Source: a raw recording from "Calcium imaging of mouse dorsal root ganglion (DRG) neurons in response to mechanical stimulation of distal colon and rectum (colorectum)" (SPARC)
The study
The authors keep DRGs connected to the colorectum ex vivo, stimulate the gut mechanically and then chemically, and record which sensory neurons respond, and in which ganglia.

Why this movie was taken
It is one of many raw recordings across ganglia and mice, not chosen for its content, and may be uneventful. It shows an L5 DRG of mouse 20200827 (zymosan group). The stimulus, read from the file name, is probably graded colorectal distension (15 to 60 mmHg); onset times are not recorded. VGLUT2 sensory neurons express GCaMP6f (brighter when calcium rises); only a small share of them serve the colon. Left: widefield fluorescence, reduced in size. Right: the same field, aligned, showing each spot's rise over baseline relative to its surroundings (black none, white 6%), lightly smoothed; it hides field-wide changes, and movement, focus shifts or debris can light it up; rings or crescents during shifts are probably dust. 175 frames, one in 7 of 1225, so brief events can be missed. No time stamps (complete recordings of this series last about 30 to 35 s); scale unknown.

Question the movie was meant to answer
Do any neurons in this ganglion change calcium during the recording, and if so which, when and for how long?

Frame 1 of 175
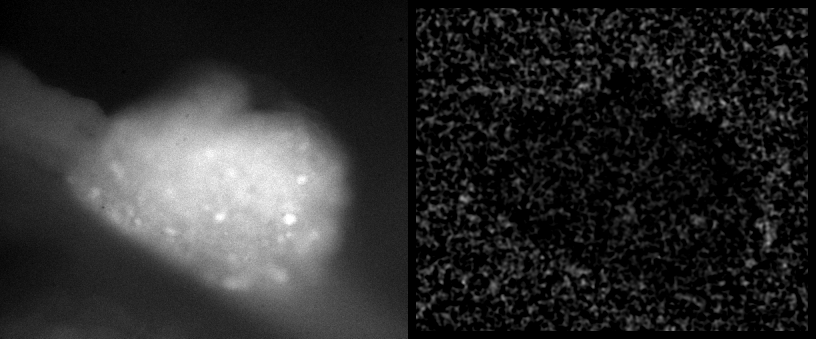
The L5 dorsal root ganglion holds the cell bodies of sensory neurons whose single axon splits, one branch running out to skin, muscle or viscera and the other into the spinal cord. A small minority of them end in the colorectal wall. When distension stretches those endings, mechanically gated channels depolarise them, and action potentials travel up the axon into the soma, where voltage-gated calcium channels open. GCaMP6f in the VGLUT2 neurons turns that calcium entry into brightness, so a responding afferent should appear as a soma-sized spot that brightens fast and decays over about a second or more after firing stops. The recording, probably made during graded distension, asks which somata do this and at what point.

At this moment the ganglion appears to be at rest. It bulges between tapering strands that are probably its root and nerve, and its diffuse glow sums many out-of-focus neurons. A few dozen somata stand out, mostly along one flank and near one end, but a bright soma may simply carry more indicator, higher resting calcium or lie closer to focus. The rise-over-baseline map shows only grain, weakest over the bright ganglion, and no soma-shaped signal, so no neuron is detectably responding yet.

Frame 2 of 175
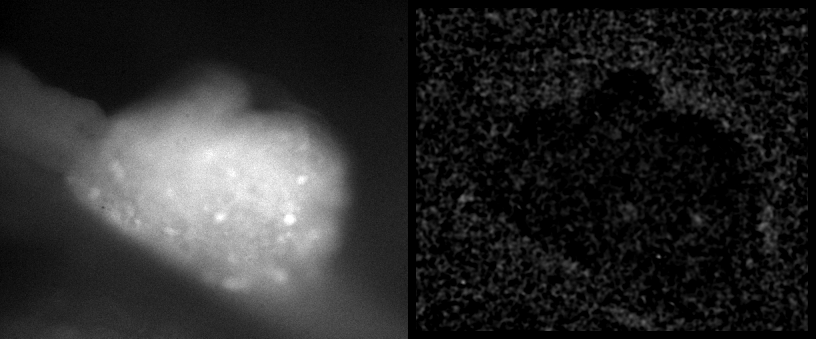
The ganglion still appears to be at rest: no soma brightens clearly in the raw fluorescence, and the same scattered cells stand out as before. In the rise-over-baseline map, two faint soma-sized patches now lie over two of the brightest neurons in the ganglion's interior. One was already faintly visible in the previous frame, and both are far below the top of the 6% scale. A weakly active afferent could look like this, but so could a bright cell whose indicator is slowly bleaching from a higher starting level, or one that has shifted slightly in focus. A true discharge should rise sharply above this level and then decay over several frames. The faint patches along the ganglion's margins persist from before and suggest slight tissue movement at the edge rather than firing. For now, nothing shows that distension has recruited a neuron.

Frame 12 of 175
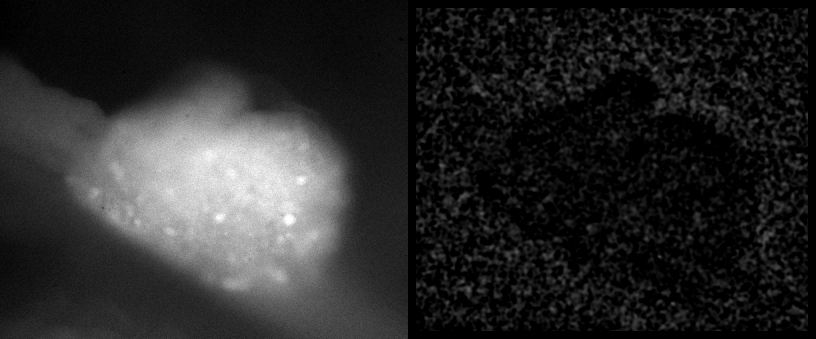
The ganglion stays quiet over this stretch, probably about two seconds, and no sensory neuron shows the abrupt calcium rise expected from a burst of action potentials. The two bright interior somata flagged earlier flicker faintly in the rise-over-baseline map through most of the interval, and both are close to the grain by the current frame.

That weakens the case for a new response, since neither cell rose before fading. The whole ganglion also dims by about 1% over these frames, so slow bleaching of the indicator is the likeliest cause, and the brightest cells should show it most. The tail of calcium entry from before the recording began is still possible. The raw view cannot settle it for the brighter of the two, because that soma is already at the top of the display. A third, even fainter patch near the nerve-side end of the ganglion comes and goes at the level of the flicker, so it does not count as firing. Either distension has not yet begun, or it is not recruiting any L5 neuron detectable here.

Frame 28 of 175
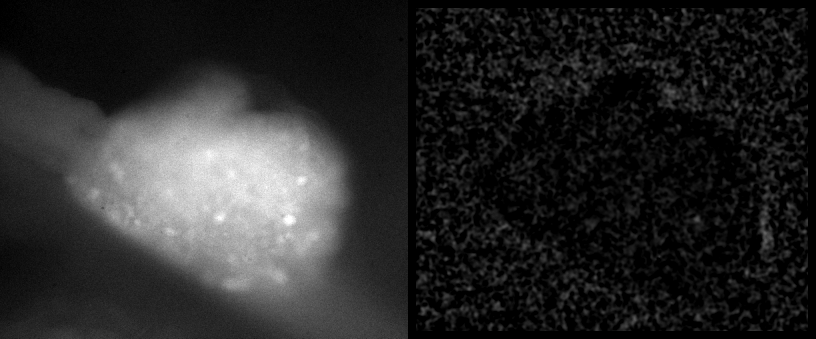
The ganglion remains quiet for roughly another three seconds, with no soma showing a calcium rise that stands clearly above the flicker. The brightest interior neuron, one of the two flagged at the start, is faintly back in the rise-over-baseline map in the current frame after being lost in the grain. The raw view saturates over this cell and cannot confirm a rise, so a few action potentials are possible but unproven. If it is firing, the patch should strengthen or persist over the next frames.

Movement is a real alternative. A faint strip has lain just outside the ganglion's rounded margin, on the side nearest this cell, since early in the interval. It is elongated, follows the edge and covers no visible soma, so it probably reflects a slight shift or swelling of the tissue, or a focus change. The colon's distension could tug the ganglion through its attached nerve, but nothing here ties the shift to the stimulus. No afferent has yet been convincingly recruited.

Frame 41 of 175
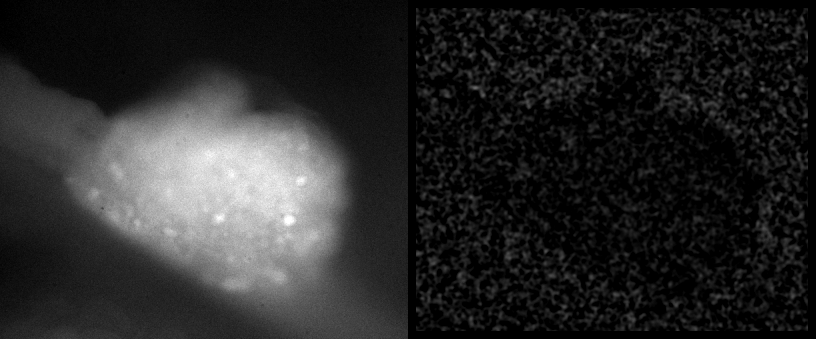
The ganglion stays quiet for roughly another two and a half seconds, and no sensory neuron shows a calcium rise clearly above the flicker. The brightest interior neuron fails the test set earlier: its faint patch does not strengthen or persist, and it is lost in the grain again by the current frame. Sustained firing would have kept its calcium raised, so bleaching with flicker or a small focus change is now the likelier explanation, though a few isolated action potentials could still go undetected in a cell that saturates the raw view.

The margin signals come and go together with tissue movement rather than firing. Early in the interval a faint band outside the ganglion's upper edge is briefly paired with a darker one just inside, as a slight displacement of that edge would produce, and the strip along the rounded end has weakened by now. Distension has still not recruited any detectable neuron, if it has begun at all.

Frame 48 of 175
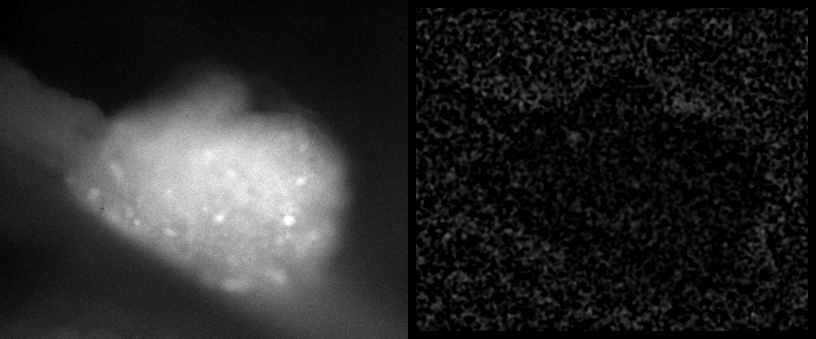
One neuron in the ganglion's upper, nerve-side interior becomes a weak candidate for activity over roughly 1.3 seconds, though nothing here amounts to a clear discharge. A faint soma-sized patch in the rise-over-baseline map is present at the start, a little clearer for the next few frames, lost in the grain, then back in the current frame. It returns to the same spot, which random grain would rarely do. The local raw fluorescence also rises by about 1.5% over its surroundings, too little for a soma to stand out by eye.

An out-of-focus VGLUT2 neuron firing a few action potentials could look like this, its calcium signal diluted by the glow of its neighbours. A sideways shift of the tissue is a poor explanation, since this smoothly lit spot would change by well under 1%, and the field is steady while the patch wavers. The field did jump slightly just before the interval began, however, so a focus change remains possible. A sharp rise and slow decay would favour firing. The bright interior somata stay quiet, so recruitment by distension remains unproven.

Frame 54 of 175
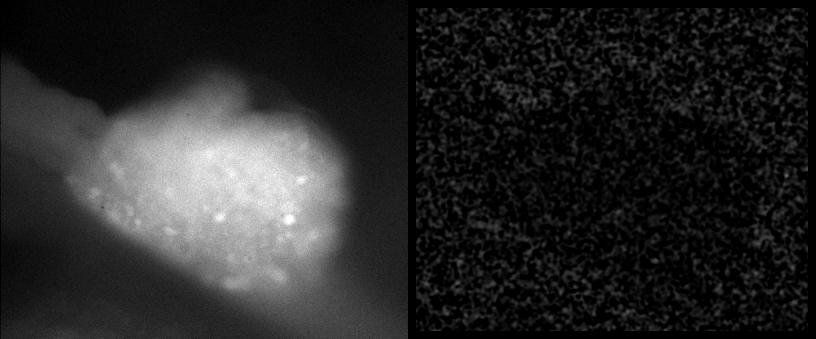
A neuron in the nerve-side half of the lower, soma-rich flank shows an abrupt, brief rise about midway through the interval. A compact patch appears from one frame to the next between two small bright somata, is present for two frames and is gone after roughly 0.4 seconds. It is about as wide as the smaller of those somata, and the raw fluorescence there rises by about 3% over its surroundings. In GCaMP6f-labelled DRG neurons a single action potential usually gives more than 3% (PMC6513768), so one or a few action potentials in a small cell, dim at rest, could produce this. The field jumps slightly at the same moment, but a shift of that size should change this spot by less than 1%. One event cannot rule out debris; a return at the same place would favour a cell.

The weak candidate in the upper, nerve-side interior holds its patch for the first frames, then dims into the grain, compatible with calcium clearing after a few action potentials. The signals along the upper margin weaken too, so a small focus change could explain that fade. The bright interior somata stay quiet, and recruitment by distension remains unproven.

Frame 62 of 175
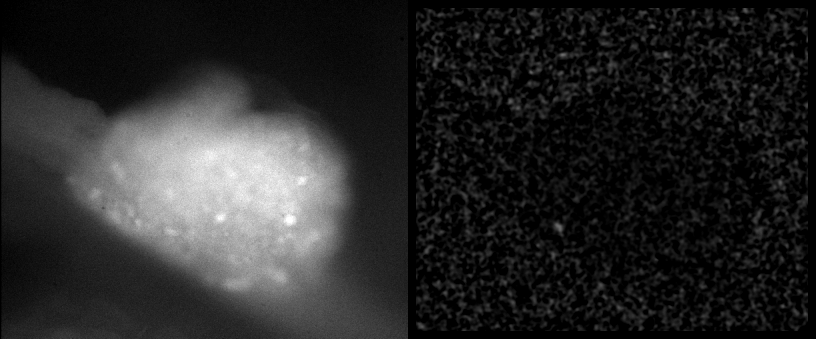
The neuron in the nerve-side half of the lower flank fires again, now as a repeating source. Its compact patch returns midway at exactly the place where it flashed in the previous interval, rises by about 3% in the raw fluorescence, decays over the next three frames, then jumps to about 4% in the current frame. Fast onsets, a slower fall and one fixed, soma-sized position are what repeated action potentials with calcium clearance would give in GCaMP6f. Debris would hardly return to the same spot. The small jumps of the field in these frames should change it by less than 1%, so a calcium rise in one small neuron is now the likeliest reading. It is not visible as a separate soma at rest, which fits a cell with little resting signal.

Another faint, compact spot, beside one of the bright interior somata, is present from the start and fades within about four frames. Seen once and weaker, it could be a second neuron's isolated event. The upper-interior candidate does not return clearly. Nothing shows yet whether the lower-flank cell serves the colon or is responding to distension.

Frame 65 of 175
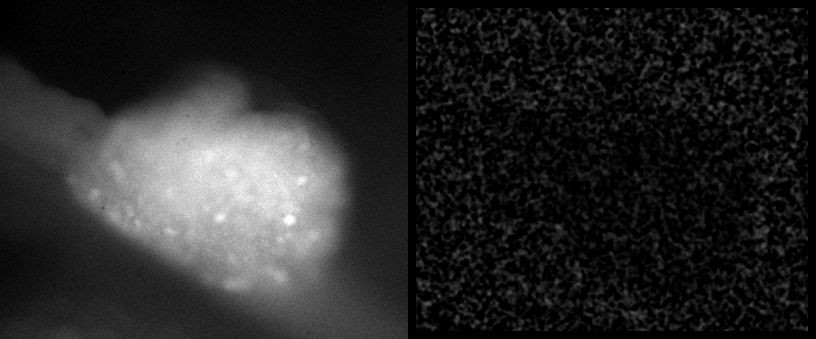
The lower-flank neuron's calcium reaches its highest level yet and then falls. Its compact patch peaks one frame into the interval, about 4% above its surroundings in the raw fluorescence, and dims over the next two frames to a faint remnant in the current one. Peak and fall take about half a second in one fixed place, which fits calcium clearance after a short burst. In DRG somata GCaMP6f usually returns to baseline within one to two seconds of a spike (PMC6513768), so this quick fall suggests few spikes.

This is the third rise at that site in roughly two and a half seconds. It speaks for a low-rate, irregular discharge, not for one isolated flash, a drifting particle or a tissue shift. It also shows no plateau of the kind steady firing would build. Colorectal afferents near threshold give only a few spikes during seconds of stimulation (PMC6513768), so such a pattern is compatible with a weak response to distension, and equally with ongoing activity of an unrelated neuron. The faint patch near the nerve fades, and no other soma joins in.

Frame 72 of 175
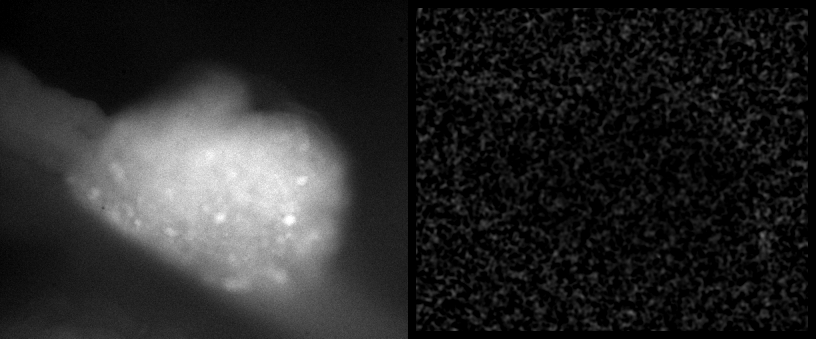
The lower-flank neuron's bout ends here. A small further rise, about 2% over its surroundings, appears at the start of the interval and fades within about three frames. The cell then stays at its resting level for the remaining frames. The whole bout, from first flash to last decay, spans roughly three seconds, with gaps between its rises. An afferent held under steady stretch might be expected to keep firing longer, so either this cell adapts quickly, the stimulus lapsed, or its activity is unrelated to the colon.

Elsewhere, a local signal appears on the upper edge of the nerve, close to where it joins the ganglion. It stands out for about two frames and is gone in the current one. No soma is visible there, and a pulse of action potentials in passing axons should not light up one rounded patch of the margin, so slight displacement of the nerve or drifting debris is likelier. The faint strip outside the ganglion's rounded end also lasts through most of the interval, again favouring small tissue movement or a focus change. The bright interior somata stay quiet.

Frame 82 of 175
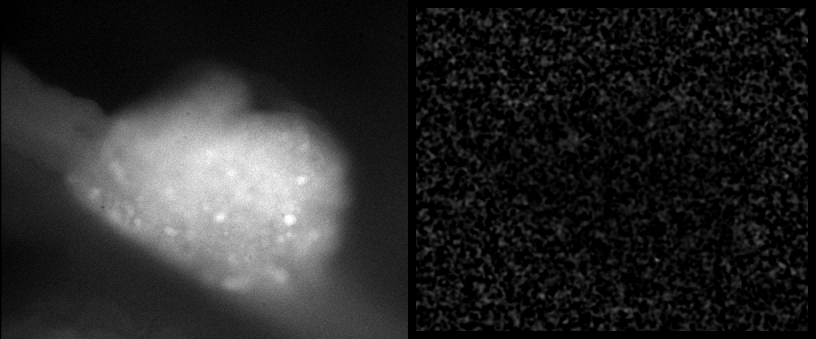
The ganglion stays quiet for nearly two more seconds, with no clear calcium transient in any sensory neuron. In the current frame a faint, soma-sized patch appears in the upper, nerve-side interior, at the place of the earlier weak candidate. If a few action potentials have let calcium into an out-of-focus neuron there, the patch should persist and then decay. For now it is a weak signal, and no soma brightens visibly beneath it. The lower-flank neuron that fired repeatedly is at or near its resting level until the last frame, where it is faintly raised.

A tiny, sharp point farther along the lower flank, toward the rounded end, recurs through much of the interval. It is much smaller than a soma and sits beside dark specks of dust; similar points appear outside the ganglion, where no neuron lies, and the field has just shifted slightly. These are dust shadows uncovered by the shift. They lie far from the active lower-flank cell, so they do not weaken its case. Faint patches return at the nerve junction and just outside the rounded end, again favouring slight tissue movement.

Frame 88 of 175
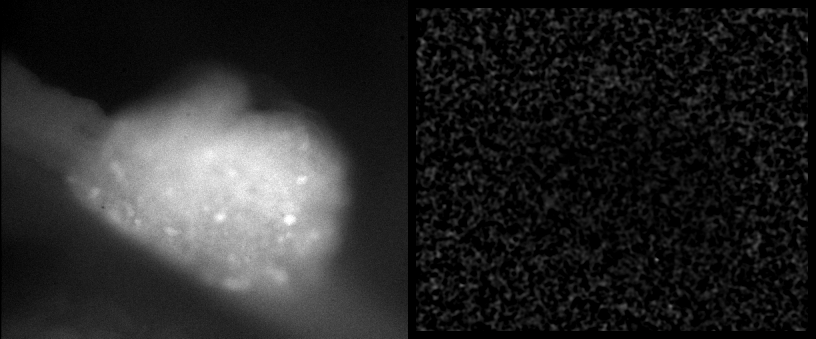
The candidate neuron in the ganglion's upper, nerve-side interior partly meets the test set for it. Its faint soma-sized patch lasts about three frames, roughly half a second, then sinks toward the grain. A second episode at the same place modestly strengthens the case for an out-of-focus VGLUT2 neuron firing a few action potentials and then clearing calcium. The patch never rises sharply, though, and no soma brightens beneath it, so a small focus change remains possible.

The repeating neuron of the lower flank also rises weakly in the first two frames and is back at rest in the third. The raw fluorescence there reaches about 3% in a single frame, so one action potential is plausible, but this is the faintest of its events. Tissue movement continues, as the strip outside the rounded end strengthens and then fades. In the current frame a broad, faint patch covers the out-of-focus upper lobe. It is larger than a soma and seen only once, so it is not evidence of firing. Tiny points flash outside the ganglion and near the rounded end of the lower flank, where dust lies. No sustained afferent discharge is visible.

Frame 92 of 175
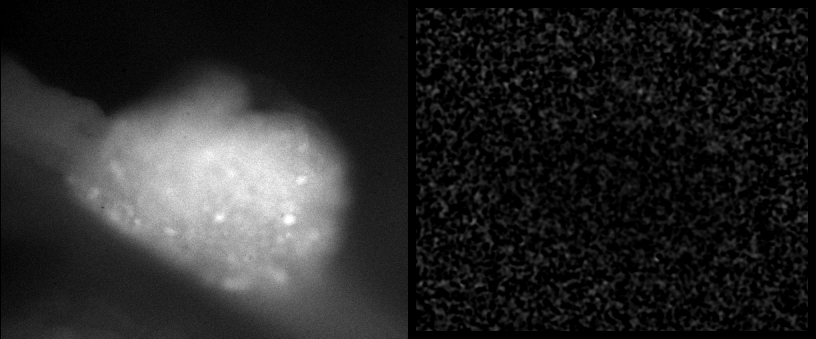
No sensory neuron shows a clear discharge over roughly 0.7 seconds, but the upper lobe patch, which I noted as seen only once, now proves more than single-frame noise. It recurs through all the following frames and shifts gradually across the out-of-focus lobe toward its free edge, with a compact brighter spot inside it in the last two. Calcium entering a firing neuron should brighten one fixed soma, so a signal that travels and is broader than a soma fits slight movement of the lobe, or something drifting over it, better than GCaMP6f activity. The compact spot could still be a blurred neuron if it stays put and then decays.

A second diffuse patch becomes faintly visible near a small soma toward the upper rounded margin. It is wider than that cell, whose raw brightness does not clearly change, so movement or focus again seems likelier. The bright interior somata stay quiet, and recruitment by distension remains unproven.

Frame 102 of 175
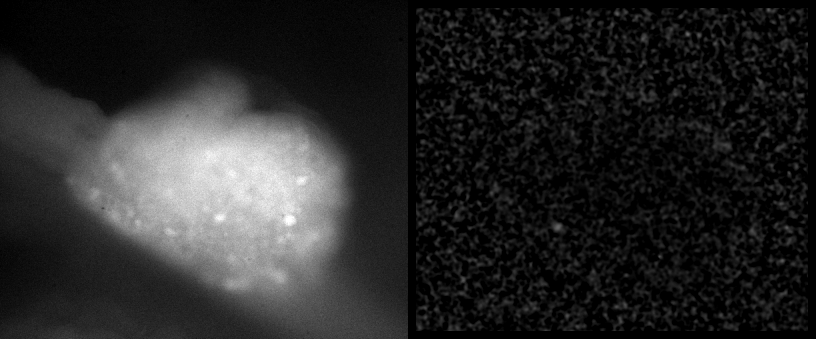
The neuron in the nerve-side half of the lower flank starts a second bout in an otherwise quiet interval of roughly 1.8 seconds. Its compact patch appears about midway, lasts three frames, sinks into the grain for about two, then returns at the same place, brighter, in the current frame. The raw fluorescence rises by about 2.5 to 3% over its surroundings each time. The site is that of its first bout to within a fraction of a soma's width, so this is one cell firing again after several seconds of near silence. It is broader than the sharp dust speck farther along the flank and well apart from it. The field shifts slightly during the first of the two rises, but only after that rise has begun, and such a shift should change this spot by less than 1%. Isolated action potentials with calcium clearing between them are the likeliest cause.

The upper lobe patch fades, as expected of passing displacement. The diffuse patch near the upper rounded margin returns late, shifting slightly and stretching along the edge, which favours tissue movement. No sustained afferent discharge is visible, and nothing ties the bout to distension.

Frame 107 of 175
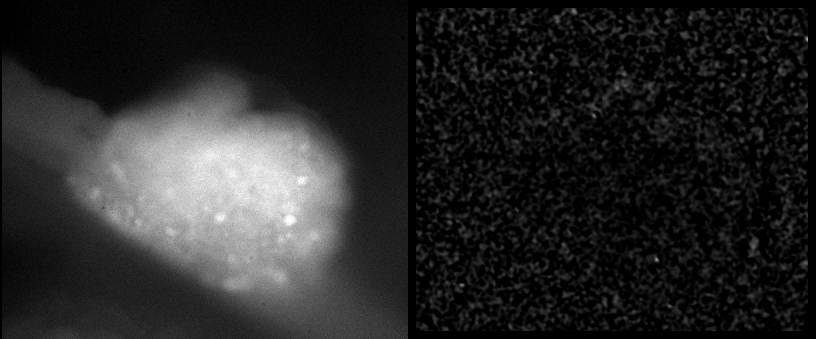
The lower-flank neuron's second bout winds down. Its compact patch stays put, holds at about 2 to 2.5% over its surroundings in the raw fluorescence for three frames, roughly half a second, then dims and is lost in the grain by the current frame. The short plateau before the fall suggests that one or two further action potentials kept its calcium raised, followed by clearance as GCaMP6f dims. With two bouts several seconds apart at one fixed, soma-sized site, this is the clearest active neuron in the ganglion so far. The quick return to rest argues against steady firing.

The tissue then moves. The field shifts slightly in the last two frames, the upper lobe patch and the strip outside the rounded end return, and sharp dust specks reappear, one of them outside the ganglion, while the neuron's signal is already falling. The diffuse patch near the upper rounded margin fades as faint signal spreads inward from it, unlike calcium in one fixed soma. The bright interior somata stay quiet. Distension may have recruited this cell, but without stimulus times that remains unproven.

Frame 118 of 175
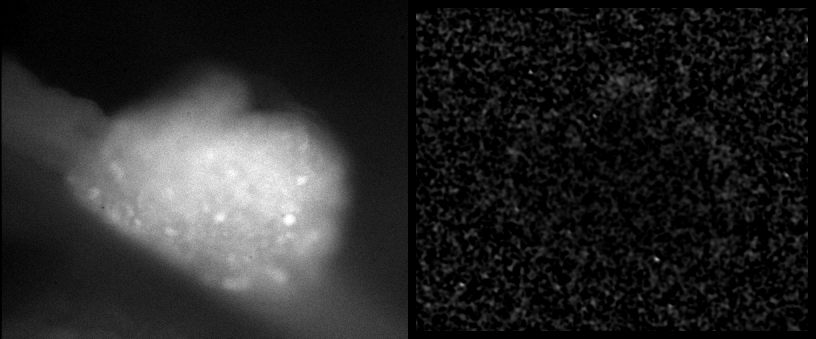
No sensory neuron shows a clear calcium transient over roughly two seconds, and the ganglion's main change is probably mechanical. The upper lobe patch, which I took for passing displacement, persists through the interval and is slightly clearer at the end, so a slower drift or focus change of the lobe now fits better. A faint band also comes and goes inside the upper rounded margin, extending farther down that edge in the current frame. Both signals are broader than one soma and follow the ganglion's contour. Several deep, blurred neurons with slowly rising calcium could add to the glow, but no individual soma sharpens or brightens beneath it.

The repeating lower-flank neuron rests between bouts. The candidate in the upper, nerve-side interior faintly returns at its usual place for about seven frames, roughly 1% in the raw fluorescence, close to dust specks; a fixed, out-of-focus neuron remains possible there, but the signal is too weak to call. The strip outside the rounded end fades early, while the sharp specks stay fixed. The bright interior somata remain quiet, so nothing yet resembles an afferent discharging throughout a distension step.

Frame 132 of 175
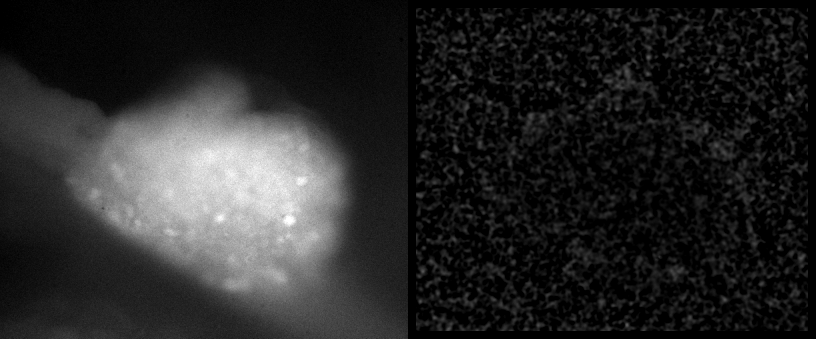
The lower-flank neuron fires its third bout, in an interval of roughly 2.5 seconds. Its compact patch appears early, dips, then jumps to its brightest about midway, more than 4% over its surroundings in the raw fluorescence, before fading over the next several frames. Two quick rises and a slower decay together last between one and a half and two seconds. The patch lies at the same place as in both earlier bouts and is soma-sized, so this is the same cell. A short burst of action potentials, with calcium building on what remained from the first spikes and then clearing, explains it well. The gaps between bouts are several seconds long, a spacing that pressure steps could impose, but intermittent activity unrelated to the colon would look the same.

Elsewhere, the upper lobe patch persists, and diffuse patches strengthen at the upper nerve-side shoulder and inside the upper rounded margin. Broad, slow changes at several edges favour continued drift or a focus change over coordinated firing. The sharp dust specks vanish when the field jumps near the end of the interval, whereas the neuron's signal faded on its own before that. The bright interior somata stay quiet.

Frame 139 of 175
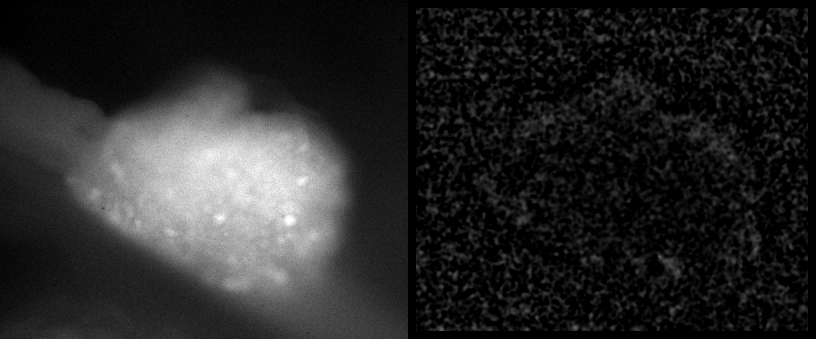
A second lower-flank site, nearer the rounded end, begins to brighten late in this interval of roughly 1.3 seconds. Its signal is faint at first, clears over the last three or four frames and is strongest in the current one, at little more than 1% in the raw fluorescence. It is broader and softer than the signal of the repeating neuron, which lies well away toward the nerve and is settling to rest. A deeper, blurred VGLUT2 neuron gaining calcium could look like this. A small dark area and a dust speck lie beside it and its outline is still irregular. The field as a whole is steady, however, so sideways displacement is a poor explanation and a local focus change the main alternative. If it is firing, the patch should hold or build and then decay in place.

Faint signal flickers but ends clearer along the upper nerve-side shoulder, the upper lobe and inside the upper rounded margin, making a broken arc that follows the contour. A strip lower on the rounded end also returns late. Slow displacement or slight swelling fits this arc better than firing in a few colonic afferents, though calcium rising in many blurred neurons is not excluded. The bright interior somata stay quiet.

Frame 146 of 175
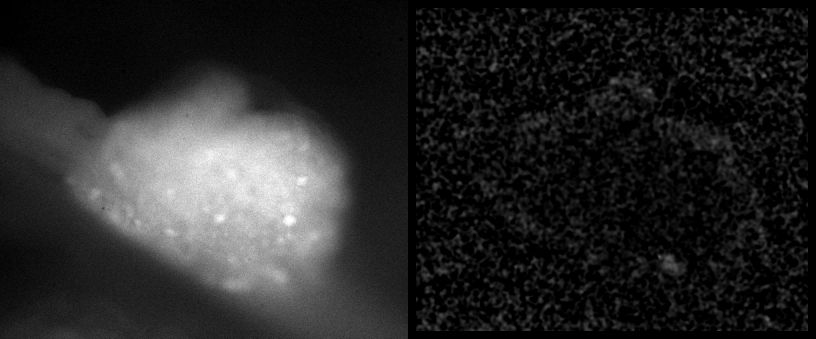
The neuron nearer the rounded end of the lower flank becomes a stronger candidate for calcium entry over roughly 1.3 seconds. Its patch is clear for the first two frames, nearly sinks into the grain midway, then returns at the same place and builds over the last three frames, rounder and brighter, to about 2% in the raw fluorescence. Two bursts of action potentials, with calcium partly clearing between them, could do this in GCaMP6f. The patch is wider than the small somata in focus, as expected of a deeper, blurred cell or of two cells overlapping. The field does not move measurably while it fades and returns, which argues against displacement; a local focus change is still possible. Firing would leave a patch that holds or decays in place. The repeating neuron on the nerve side stays at rest.

The arc along the upper contour dips and returns, still fitting drift or a focus change. Within it, a small spot near a soma inside the upper rounded margin stays fixed for the last three frames. That cell could be gaining calcium or simply coming into focus. The bright interior somata stay quiet, and recruitment by distension remains unproven.

